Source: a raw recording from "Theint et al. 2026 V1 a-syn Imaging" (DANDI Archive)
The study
The authors inject primary visual cortex (V1) of Thy1-jRGECO1a mice with alpha-synuclein pre-formed fibrils, which seed aggregates like those of Lewy body dementias, or with a control solution. They then image the awake mice through a cranial window over the following months, at rest and during drifting gratings.

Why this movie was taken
It is one of many recordings collected to measure neuronal activity over time; it was not chosen for what it shows and may be uneventful. The mouse is awake, head-fixed, facing a black screen with no visual stimulus, 5 months after injection; the file does not say whether fibrils or control were injected. The field is in upper layers of V1. Left: jRGECO1a fluorescence, which brightens when neurons and their processes fire; it does not report aggregates. Right: rise above baseline (dF/F against each pixel's 30th percentile in the clip), 0% black to +81% white; faint flickering grain is photon noise. The clip is a 59.6 s excerpt, 150 frames about 0.4 s apart, each averaging 4 raw frames. Pixels are 1.1 µm. Frames were rigidly aligned, but motion in depth remains; bleaching is uncorrected. Contrast is fixed; the image is smoothed and may be rotated or mirrored.

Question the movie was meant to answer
Which cells or processes, if any, change in brightness without visual stimulation, when and how often, and are changes isolated or shared across the field?

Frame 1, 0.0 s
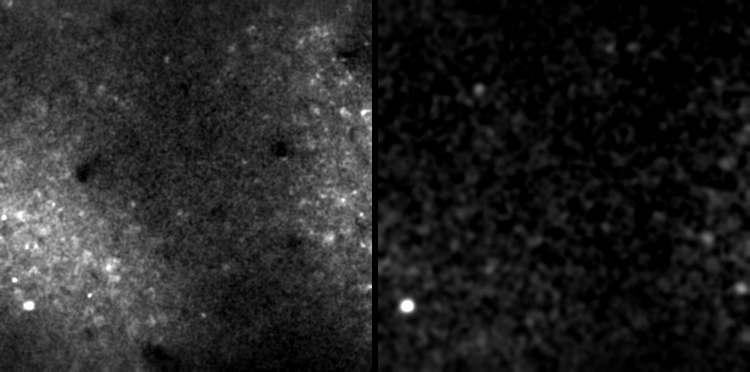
The field is the upper layers of awake mouse V1, where Thy1-driven jRGECO1a labels mainly excitatory neurons along with their dendrites and axons. When a neuron spikes, voltage-gated channels admit calcium, the sensor binds it, and fluorescence rises within tens of milliseconds and then decays over several hundred, so at 0.4 s per frame a short burst should span only a few frames. Without a visual stimulus, activity must come from recurrent cortical input, thalamic drive and brain state such as arousal or movement. The recording asks how much of this ongoing firing exists, and whether it is private to single cells or shared. In other work, alpha-synuclein aggregates alter synapses and excitability, but this animal's treatment is unknown.

Labelled neuropil is brightest in two flanking patches, with a dimmer band between them, perhaps shaded by an overlying vessel or weaker in expression. The small dark gaps are probably vessels in cross-section. At this moment the network is mostly quiet: one compact structure in the lower-left patch, a small soma or a thick process cut across, is far above its baseline, while a few others are faintly raised and the surrounding neuropil stays near baseline. That structure was probably already active when the clip began.

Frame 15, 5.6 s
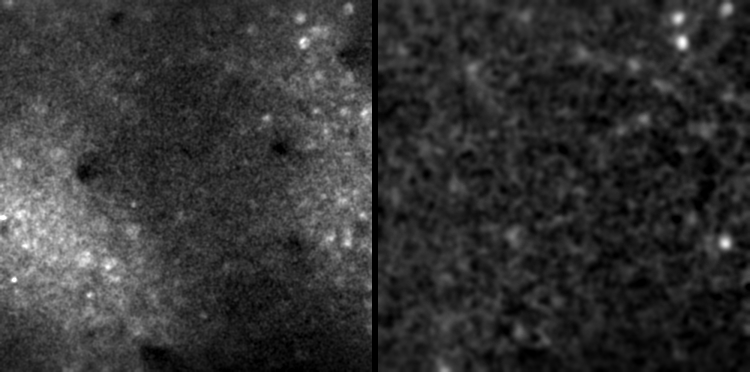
The network moves from solitary firing to a loosely shared episode. At first single neurons take turns: a cell at the right edge goes off scale at 0.4 s, a close neighbour of the initially active structure fires at 0.8 s as that structure fades, and both are quiet by 1.6 s. The right-edge cell fires again at 2.8 s and partly recovers at 3.6 s, so it probably fired two bursts, and another border cell fires at 2.0 and 4.0 s. Such brief transients suit short spike bursts followed by calcium clearance.

At 4.4 s signal rises by about 10% across the field, with several separated cells raised in that frame or the next. Fine structures stay sharp then, so shared input to many fine processes, perhaps with an arousal change, is a reasonable reading. Two upper-right cells dim at 5.2 s and are raised again at 5.6 s with a neighbour. One shows a bright ring around a darker centre, as expected of a soma whose nucleus excludes the sensor, so many of these compact signals are probably cell bodies. The second field-wide rise, at 5.6 s, comes as structures begin to blur, so movement may contribute to it.

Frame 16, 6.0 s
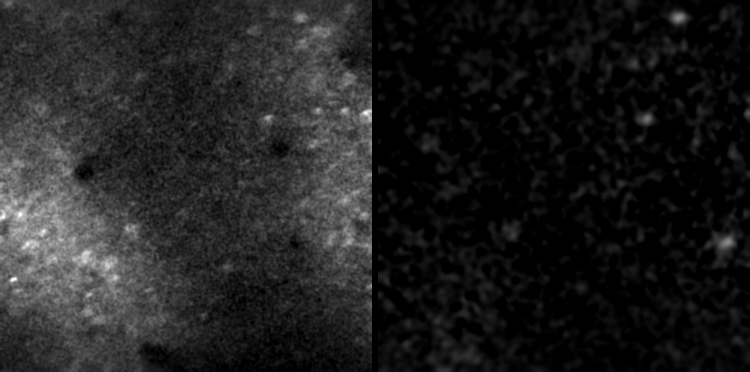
The shared episode appears to end here, but the tissue is displaced, so silence and movement cannot be cleanly separated. Signal across the field falls from about 12% above baseline to none within one 0.4 s frame. Small structures, which had been losing sharpness since 5.2 s, are now the most blurred so far and smeared sideways, as if the brain moved while this frame was averaged, perhaps because the mouse shifted.

The ring-shaped soma in the upper-right patch goes from strongly raised to indistinguishable from its surroundings. Clearance alone could do much of this: after visual responses in Thy1-jRGECO1a mice, fluorescence halves in about 110–180 ms [PMC6181368], so one frame is long enough for a single burst to fade. Movement therefore makes the second field-wide rise harder to read than the first, which came while structures were sharp.

A few sites outlast the drop: the ring cell's upper neighbour and the cell toward the right edge stay raised but dimmer, while one near the centre-right remains modestly raised. These probably carry residual calcium or are still firing, though movement makes their amplitudes unreliable.

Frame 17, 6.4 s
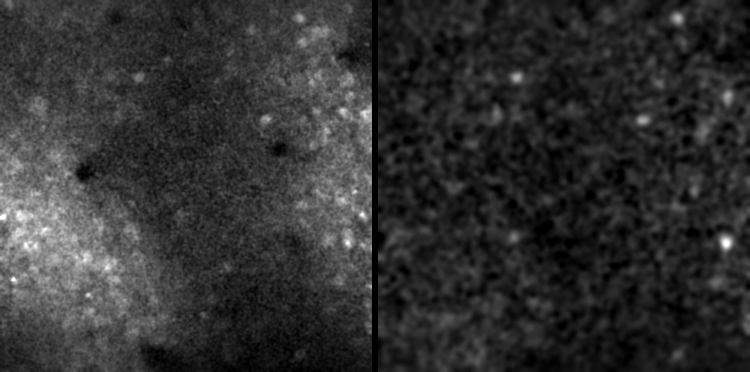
Signal returns across the field within one frame, but the tissue has not settled: small structures are only slightly sharper than at 6.0 s and remain blurred compared with the opening seconds. A broad rise can thus come and go while the brain is displaced, so neither the drop nor the return simply reports focus. Shared calcium in the neuropil and movement are both still possible causes.

The cell toward the right edge is now the strongest, compact where it had been smeared. Fresh spikes probably added calcium, though a small shift in position could enlarge the gain. The centre-right cell and the ring cell's upper neighbour are still raised. A small structure in the upper field, at the left border of the dim band, and another near the right edge stand out where neither did at 6.0 s. They may be newly active or newly in focus.

The ring-shaped soma does not return with them, so some of its loss may be real calcium clearance, unless its depth still differs. Several scattered cells thus share raised calcium against a broad background rise.

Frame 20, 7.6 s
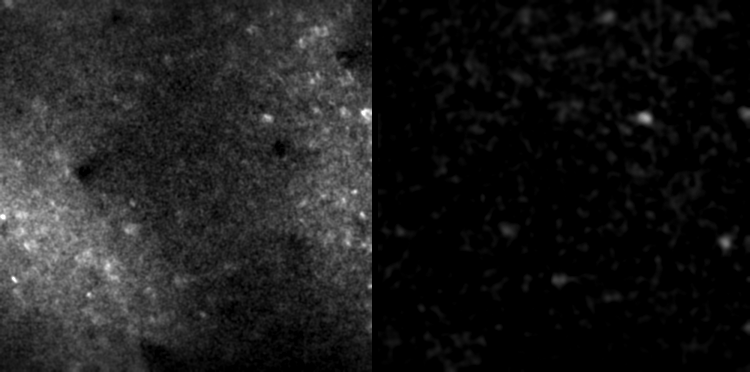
Several neurons are active together at 6.8 s before firing becomes sequential again. The right-edge cell peaks then, alongside a cell near the left of the dim band, one in the right patch, its neighbour nearer the border and an upper right-patch cell. The right-edge cell then dims over the next two frames, a gradual fall that fits jRGECO1a releasing calcium after a burst. The centre-right cell is nearly at baseline at 6.8 s, jumps to its strongest level at 7.2 s and is partly decayed by 7.6 s, so it probably fired a fresh burst just as the others were recovering.

The dim-band cell is high for only one frame, as is a structure beside the dark vessel-like gap at 7.2 s. They may be brief events or processes drifting through focus.

Signal across the field falls from 6.8 to 7.6 s while small structures grow sharper. Unlike the 6.0 s drop, this decline accompanies returning focus. The two cells' final dimming is therefore unlikely to be mere blurring and is probably clearance, with the shared background subsiding around them.

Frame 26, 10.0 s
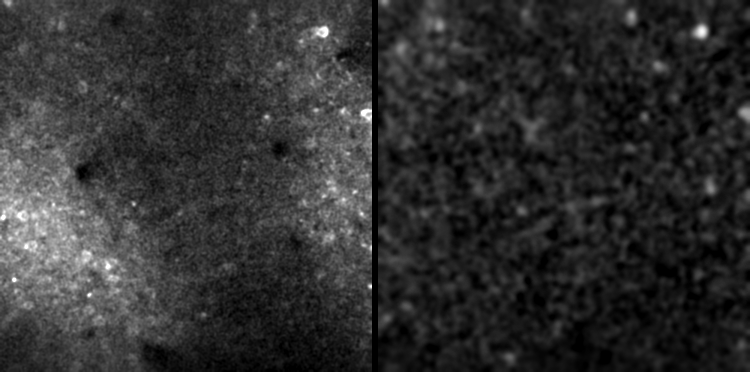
Neurons in this stretch fire mostly one or two at a time, each burst leaving a calcium tail that fades within about a second. The cell cut by the right border, in the upper-right patch, jumps at 8.0 s, is clearly dimmer at 8.4 s and nearly back to baseline by 8.8 s. A cell at the inner edge of the lower-left patch also peaks at 8.0 s. At 9.2 s a cell on the inner side of the upper-right patch and another on the right border fire in the same frame. The inner cell fades at 9.6 and 10.0 s. Because it keeps fading while the field-wide signal rises at 10.0 s, this decay is probably calcium clearance.

At 10.0 s a ring-shaped soma in the upper-right patch becomes the strongest site, after a weaker rise at 9.2 s, and the border cell rises again. Signal climbs by about 8% across the field in that frame, while small structures stay as sharp as before. Refocusing therefore explains little of it, and calcium in the neuropil from shared input is more likely; in mouse V1, neuropil signals are coherent over at least 200 µm [PMC5519560]. A uniform change in collected light cannot be excluded.

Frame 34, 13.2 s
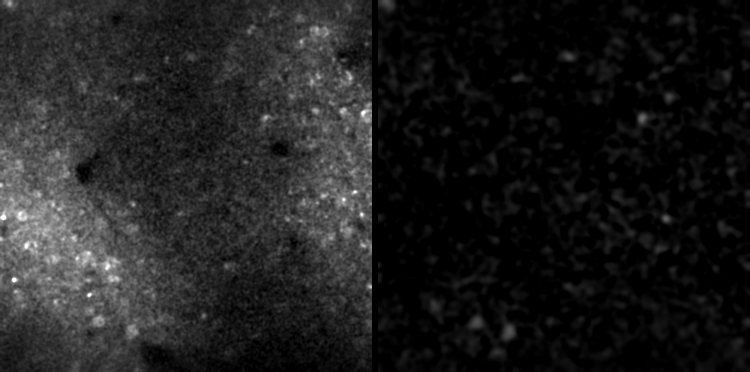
Several separated neurons now fire within about a second of each other, in a staggered cluster. A right-patch cell is already strong at 10.8 s, and a weaker one in the upper dim band joins by 11.2 s. At 11.6 s an upper-left soma fires strongly, with a cell at the inner edge of the upper-right patch. The upper-left soma stays high through 12.4 s while the right-patch cell fades, so each has its own time course, as real calcium transients should.

Signal around the upper-left soma also rises, about twice as much in the upper left as in the lower field. It appears with sharp structures, so local neuropil receiving shared input is the likelier cause, rather than tissue tilt.

By 12.8 s nearly all these cells are near baseline, with a different right-patch cell raised. At 13.2 s only weak signals remain, including two cells below the lower-left patch. The background declines stepwise over more than a second as focus stays good, so both cells and neuropil have probably cleared their calcium and the network has quietened.

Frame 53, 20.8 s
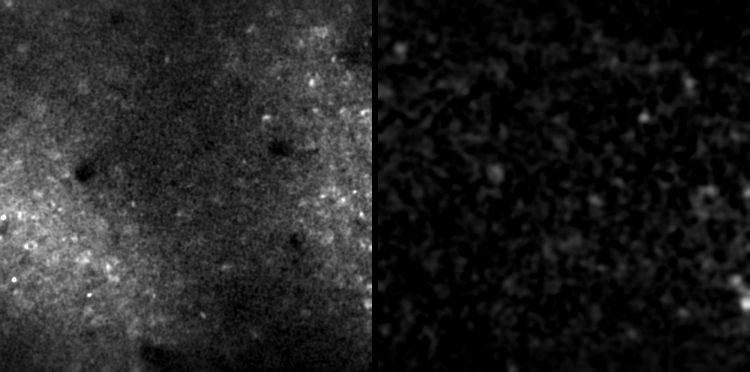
Neurons keep firing sparsely, with changing participants and no burst that recruits most cells. The right-patch cell from 10.8–12.4 s fires again at 14.8 s and is joined at 15.2 s by a close neighbour and, more weakly, a lower-left ring-shaped soma; all fade by 15.6 s or soon after. The neighbours' near-coincidence suggests shared local drive, though chance is possible. A cell at the upper border is raised at 16.4–16.8 s, one below the right patch at 17.6 s, and at 18.0 s a left-border cell and one in the lower dim band fire together.

At 19.6 s an upper-left soma and the cell below the right patch are raised together, the soma peaking at 20.0 s. Both have faded by 20.8 s, when a right-border structure and its close neighbour become the strongest sites.

Signal across the field nearly vanishes at 18.4 s and returns by 19.6 s while small structures remain sharp. That swing is more likely shared neuropil activity than a large movement. A soma just above the centre-right gap is weakly raised at 13.2–14.8 s, fades, and is raised again at 19.6–20.8 s, perhaps slow firing, although slight depth drift could mimic it.

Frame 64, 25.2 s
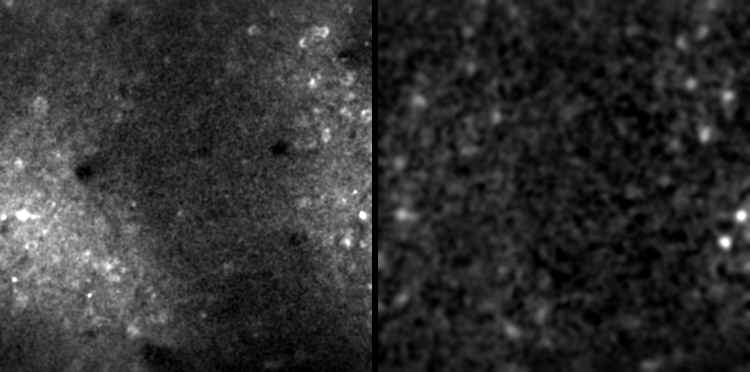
Several separated neurons fire in the same frame at 22.0 s, a tighter coincidence than the earlier staggered clusters. The soma above the centre-right gap peaks first, at 21.2 s, and a faint field-wide rise follows at 21.6 s. Then two adjacent right-edge cells, a lower-left cell and one beside the left vessel-like gap jump together at 22.0 s; all are much weaker at 22.4 s and near baseline by 22.8 s, as calcium clearance predicts. Shared input, perhaps with arousal, could recruit them.

After a lull, the large lower-left soma rises from 24.0 s and peaks at 24.4 s with an upper-right ring-shaped soma and a cell in the lower field. Their dimming at 24.8 s is staggered, and the lower-left soma partly recovers at 25.2 s. That soma is bright even at 23.6 s, when its dF/F is low, so its baseline is high.

At 25.2 s two cells near the right edge become strongest. One of them is again accompanied by the two right-patch cells that rose with it at 6.8 s, so a small group may be coactive repeatedly. Signal across the field stays about 10% raised, with sharpness changing only slightly, so refocusing alone cannot easily explain these handovers.

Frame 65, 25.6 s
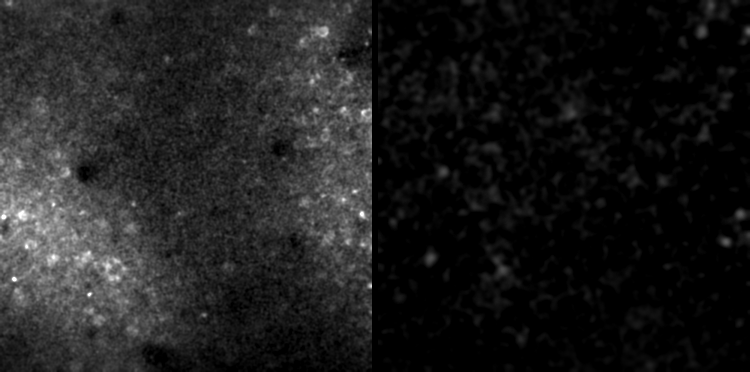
Activity subsides across the field within one 0.4 s frame, and because small structures keep their sharpness, falling calcium explains this better than a movement. The signal drops from about 10% above baseline to none. In Thy1-jRGECO1a mice fluorescence halves within roughly 110–180 ms after visual responses [PMC6181368], so neuropil could clear most of a brief rise in this time, although a uniform change in collected light would look similar.

The large lower-left soma shrinks to a smaller, dimmer profile and the upper-left ring fades, as expected when a strongly raised cell returns toward its high baseline. Rings elsewhere in the lower-left patch stay clear, so the plane has not obviously changed. This makes it likelier that the soma's earlier rise was real firing.

The two neighbours near the right edge fall to about a third of their previous rise but remain above baseline. They probably still hold calcium from their recent bursts. The weak signals left in the lower-left patch and beside the left vessel-like gap are too small to count as fresh firing.

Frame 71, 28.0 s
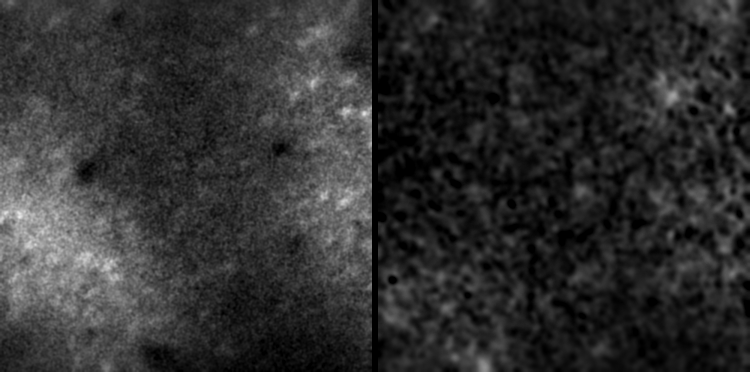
Firing in this stretch is concentrated in the right patch, and single cells rather than the whole network drive it. A cell cut by the right border rises at 26.0 s, reaches the strongest signal of the interval at 26.4 s, then is much weaker by 26.8 s and close to baseline at 27.2 s. It peaks while signal falls across the field and structures are sharp, so a real spike burst followed by calcium clearance is more likely than refocusing.

Below it, one cell activates at 26.8 s, and by 27.2 s the two neighbours from 25.2 s have risen again beside it. One of the pair stays strong at 27.6 s as the others fade, which suggests separate bursts, perhaps under shared local drive. Small structures are already losing sharpness at 27.2 s, so these amplitudes are less secure.

At 28.0 s the tissue has clearly moved: persistently bright puncta almost vanish and somata blur. Signal across the field nevertheless rises, so a broad rise does not mark good focus. The diffuse glow in the upper-right patch could be out-of-focus activity, but it is not secure evidence of firing.

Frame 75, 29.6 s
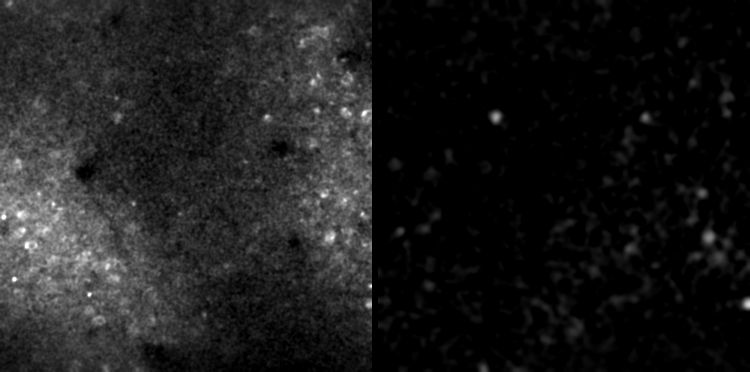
Several separated neurons are raised together at 28.4 s, a shared burst comparable with the one at 22.0 s. Two right-patch cells are off scale, while two in the dim band are weaker. Focus also largely returns in that frame, so the bursts may have begun while the tissue was displaced. The 28.0 s glow lies beside the upper right-patch cell, which makes out-of-focus firing there more plausible.

The participants then follow separate courses. The upper cell weakens through 28.8 s and is still weaker when small structures sharpen at 29.2 s, so its decline is probably calcium clearance. The lower cell dims in the blurred frame, is strong again at 29.2 s and fades by 29.6 s; movement may have hidden sustained calcium, or it fired again.

At 29.2 s signal rises more strongly in the right half of the field, around several raised right-patch cells, as local neuropil activity would. An upper-left soma and a cell at the lower right border rise in the same frame and are the strongest at 29.6 s. They persist while signal collapses elsewhere and focus is good, so they probably fired.

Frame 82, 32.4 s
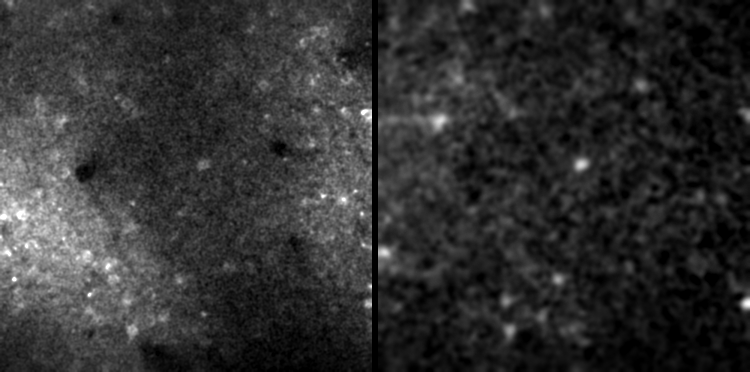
Neurons again fire in a staggered sequence, now mainly in the upper-left field and dim band. The upper-left soma from 29.6 s is already weaker at 30.0 s. A neighbour above it is strong by 30.4 s, strongest at 31.2 s and weak by 32.0 s. A cell at the left border of the dim band jumps at 30.4 s, peaks at 30.8 s, then fades in steps to a trace by 32.0 s. That time course outlasts a single brief burst, so it probably fired a prolonged train. A cell below the right patch is high with it at 30.4–30.8 s. Two cells on the inner side of the right patch join at 31.2 s, suggesting shared drive, though coincidence is possible.

At 32.4 s signal jumps by about 10% across the field, most in the upper left, and a dim-band soma, a left-border cell and an upper-left structure are raised with it. Small structures lose little sharpness, so shared synaptic input reaching local neuropil and a few cells is more likely than a depth shift. The lower right border cell is off scale at 32.0 s and still high at 32.4 s, so it probably fired again.

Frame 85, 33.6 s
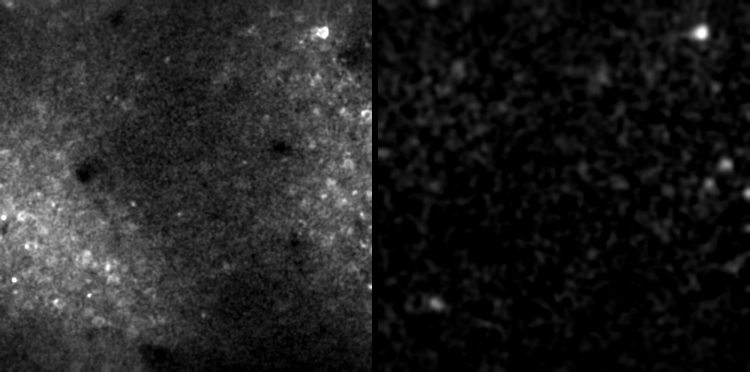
A neuron near the top of the right patch fires a strong burst, giving this interval's largest calcium rise. It is barely distinguishable at 33.2 s and off scale by 33.6 s. Signal across the field is by then almost back to baseline and small structures are as sharp as before, so neither a general rise nor refocusing explains it. Weaker signals in the right patch and in one lower-left cell appear in the same frame and may be modest firing.

The dim-band soma from 32.4 s weakens by 32.8 s, while signal across the field stays high, and is lost by 33.2 s. This stepwise decline makes a brief calcium transient likely. An upper-left soma peaks at 32.8 s, remains weaker at 33.2 s and is almost at baseline by 33.6 s. Activity thus passes between separated cells, without one synchronous burst.

The field-wide signal itself declines in two steps, from about 11% at 32.8 s to 5% and then 1%, strongest at first in the upper left. Without a change in focus, this looks like neuropil calcium clearing as shared input ends rather than movement.

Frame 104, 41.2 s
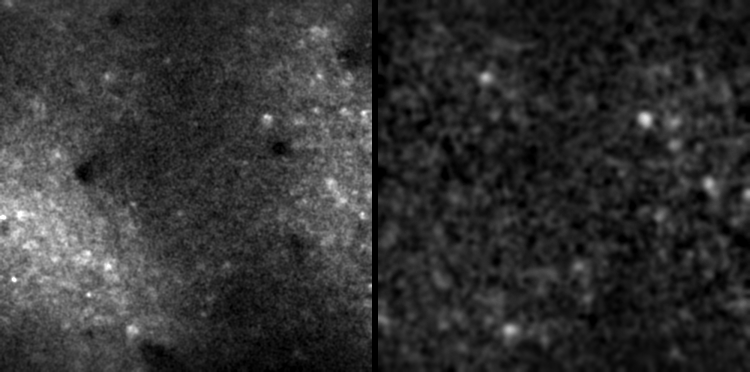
The network alternates between quiet stretches and clusters, the strongest of which comes at 38.0 s. The cell near the top of the right patch has largely cleared by 34.8 s, while two right-border cells and one inside the right patch fire together at 34.4 s. After a lull, a cell at the lower margin of the left patch rises at 37.2–37.6 s.

At 38.0 s four right-patch and border cells jump within one frame and stay high at 38.4 s. Three of them were raised together at 25.2 s, which suggests a recurring coactive group; in other mice such ensembles are part of spontaneous V1 activity [PMC8376248]. The tissue is blurred here, but two of them decline stepwise through 38.8 and 39.2 s, as calcium would. At 38.8 s a dim-band cell and another right-patch cell are raised as well.

Signal across the field sinks to its lowest at 40.0 s with sharp structures. One right-patch cell nevertheless climbs from 40.0 to 40.8 s. By 41.2 s the soma above the centre-right gap, an upper-left cell and the lower-margin cell are also raised, the last probably for a second time, while signal is about 11% up and structures soften slightly.

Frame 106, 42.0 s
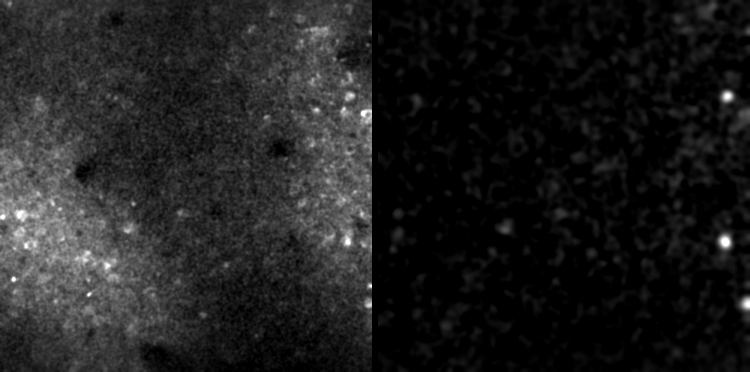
Three neurons in the right patch and at its border fire nearly together, and they are the same cells that burst together at 38.0 s. An upper and a lower cell, about 160 µm apart, jump within one frame at 41.6 s and remain strong at 42.0 s. A cell on the lower right border shows a weaker, drawn-out signal at 41.6 s and is strong and compact by 42.0 s. The fourth member of the 38.0 s cluster is only weakly raised. Signal across the field falls meanwhile, so a general rise cannot explain them. The 41.6 s frame is blurred, but the cells stay high when structures sharpen at 42.0 s. Repeated pairing makes shared drive more plausible than coincidence, though a recurring displacement to the same depth must still be considered.

The earlier participants drop out. The soma above the centre-right gap weakens at 41.6 s and is near baseline by 42.0 s, while still faintly visible, which fits calcium clearance. The lower-left margin cell falls steeply within one frame, which this fast indicator permits, although the simultaneous blur could exaggerate it.

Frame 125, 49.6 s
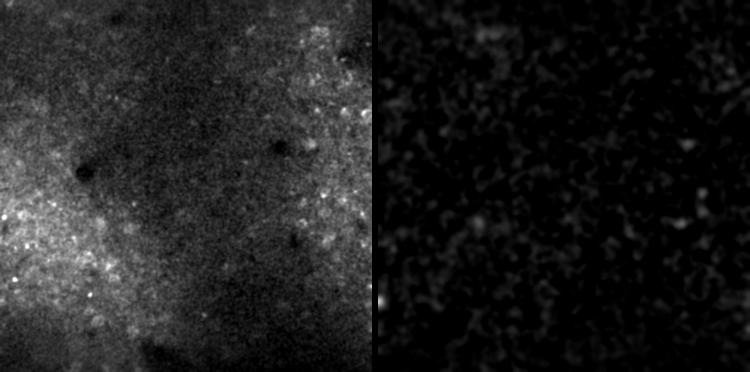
The network returns to sparse firing, with activity passing between individual neurons. The three-cell group is near baseline by 42.8–43.2 s, as calcium clearance allows. A different soma, close beside the lower of them, goes off scale at 45.6 s and stays there at 46.0 s, when another right-patch cell fires strongly for one frame. The soma then declines in steps to baseline by 47.2 s, is off scale again at 48.0 s and is weaker at 48.4 s. Structures stay sharp throughout, so it fired two separate bursts about 2.4 s apart.

A cell at the lower edge of the left patch also fires twice, at 46.4 s and more strongly at 47.2 s, when a weaker cell below the right patch is raised. Neither stands out at 48.4 s. A lower-left cell fires at 48.0 s beside the second burst of the right-edge soma. The large lower-left soma is very bright at 43.2 s with only modest dF/F, supporting a high baseline.

By 49.6 s only weak signals remain, apart from a left-border site that sideways movement could have brought into view.

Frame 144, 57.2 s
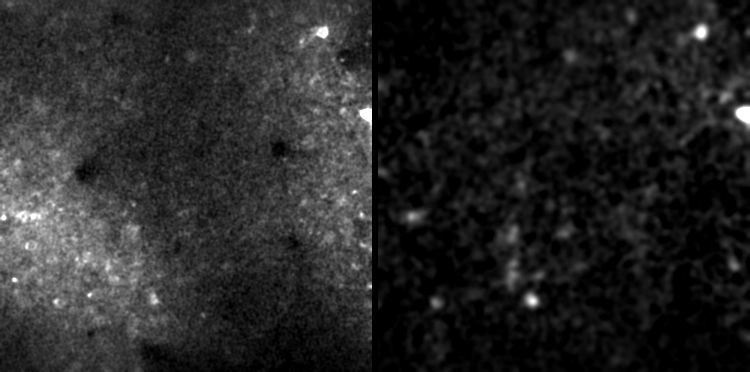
Sparse single-cell bursts give way to stronger clustered firing late in this interval. A cell below the right patch fires at 50.4 s and one below the lower-left patch at 50.8 s; both are back to baseline by 52.0 s. Modest right-border signals appear at 52.8 s, a lower-left cell goes off scale at 53.2 s, and after a quiet 54.8 s frame the soma above the centre-right gap and an upper-right cell fire at 55.2 s.

At 56.0 s that soma is raised again together with the upper and lower right-patch cells that paired at 38.0 and 41.6 s. The lower one peaks at 56.4 s and both decline by 56.8 s. Structures are nearly as sharp as usual, so this repeat strengthens the case for a recurring coactive pair.

At 57.2 s a different set takes over: a cell on the right border gives one of the clip's largest rises, joined by a cell near the top of that patch and another below the lower-left patch. This turnover fits loosely shared recruitment, perhaps by arousal, rather than one synchronous burst. Sharpness dips only slightly, so the border cell's growth from a small bright spot to a large profile most likely reflects an intense burst.

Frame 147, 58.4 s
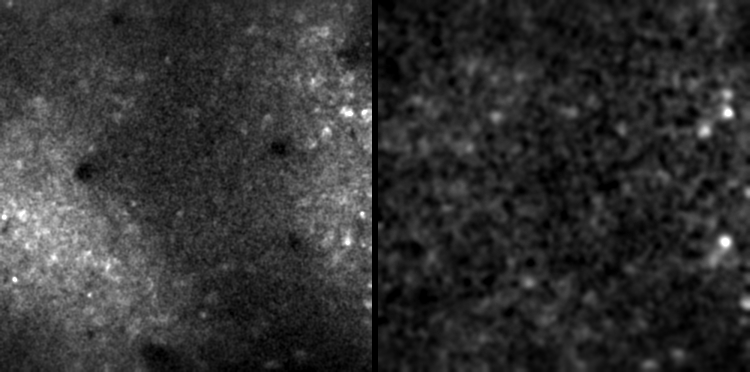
The neurons from the late burst clear their calcium, and a different group in the right patch then becomes active. The right-border cell is still off scale at 57.6 s but its profile shrinks, while the cell near the top of that patch and the one below the lower-left patch dim. By 58.0 s only weaker residues remain at the border and below the lower-left patch. The top cell's ring is still visible when its dF/F has reached baseline, and signal across the field has partly recovered by then, so clearance fits better than loss of focus. The border cell's decline also supports the intense burst inferred at 57.2 s.

At 58.4 s, three close neighbours just inside the border cell and one strong cell lower in the right patch rise within a single frame. Two of the three and the lower cell were raised together at 25.2 and 38.0 s, so this looks like the same small group recruited again, under shared drive or an arousal change. However, signal jumps by about 11% over baseline everywhere and lower-left rings blur, so a depth shift may enlarge some of these gains. One further frame of decay would help separate the two.

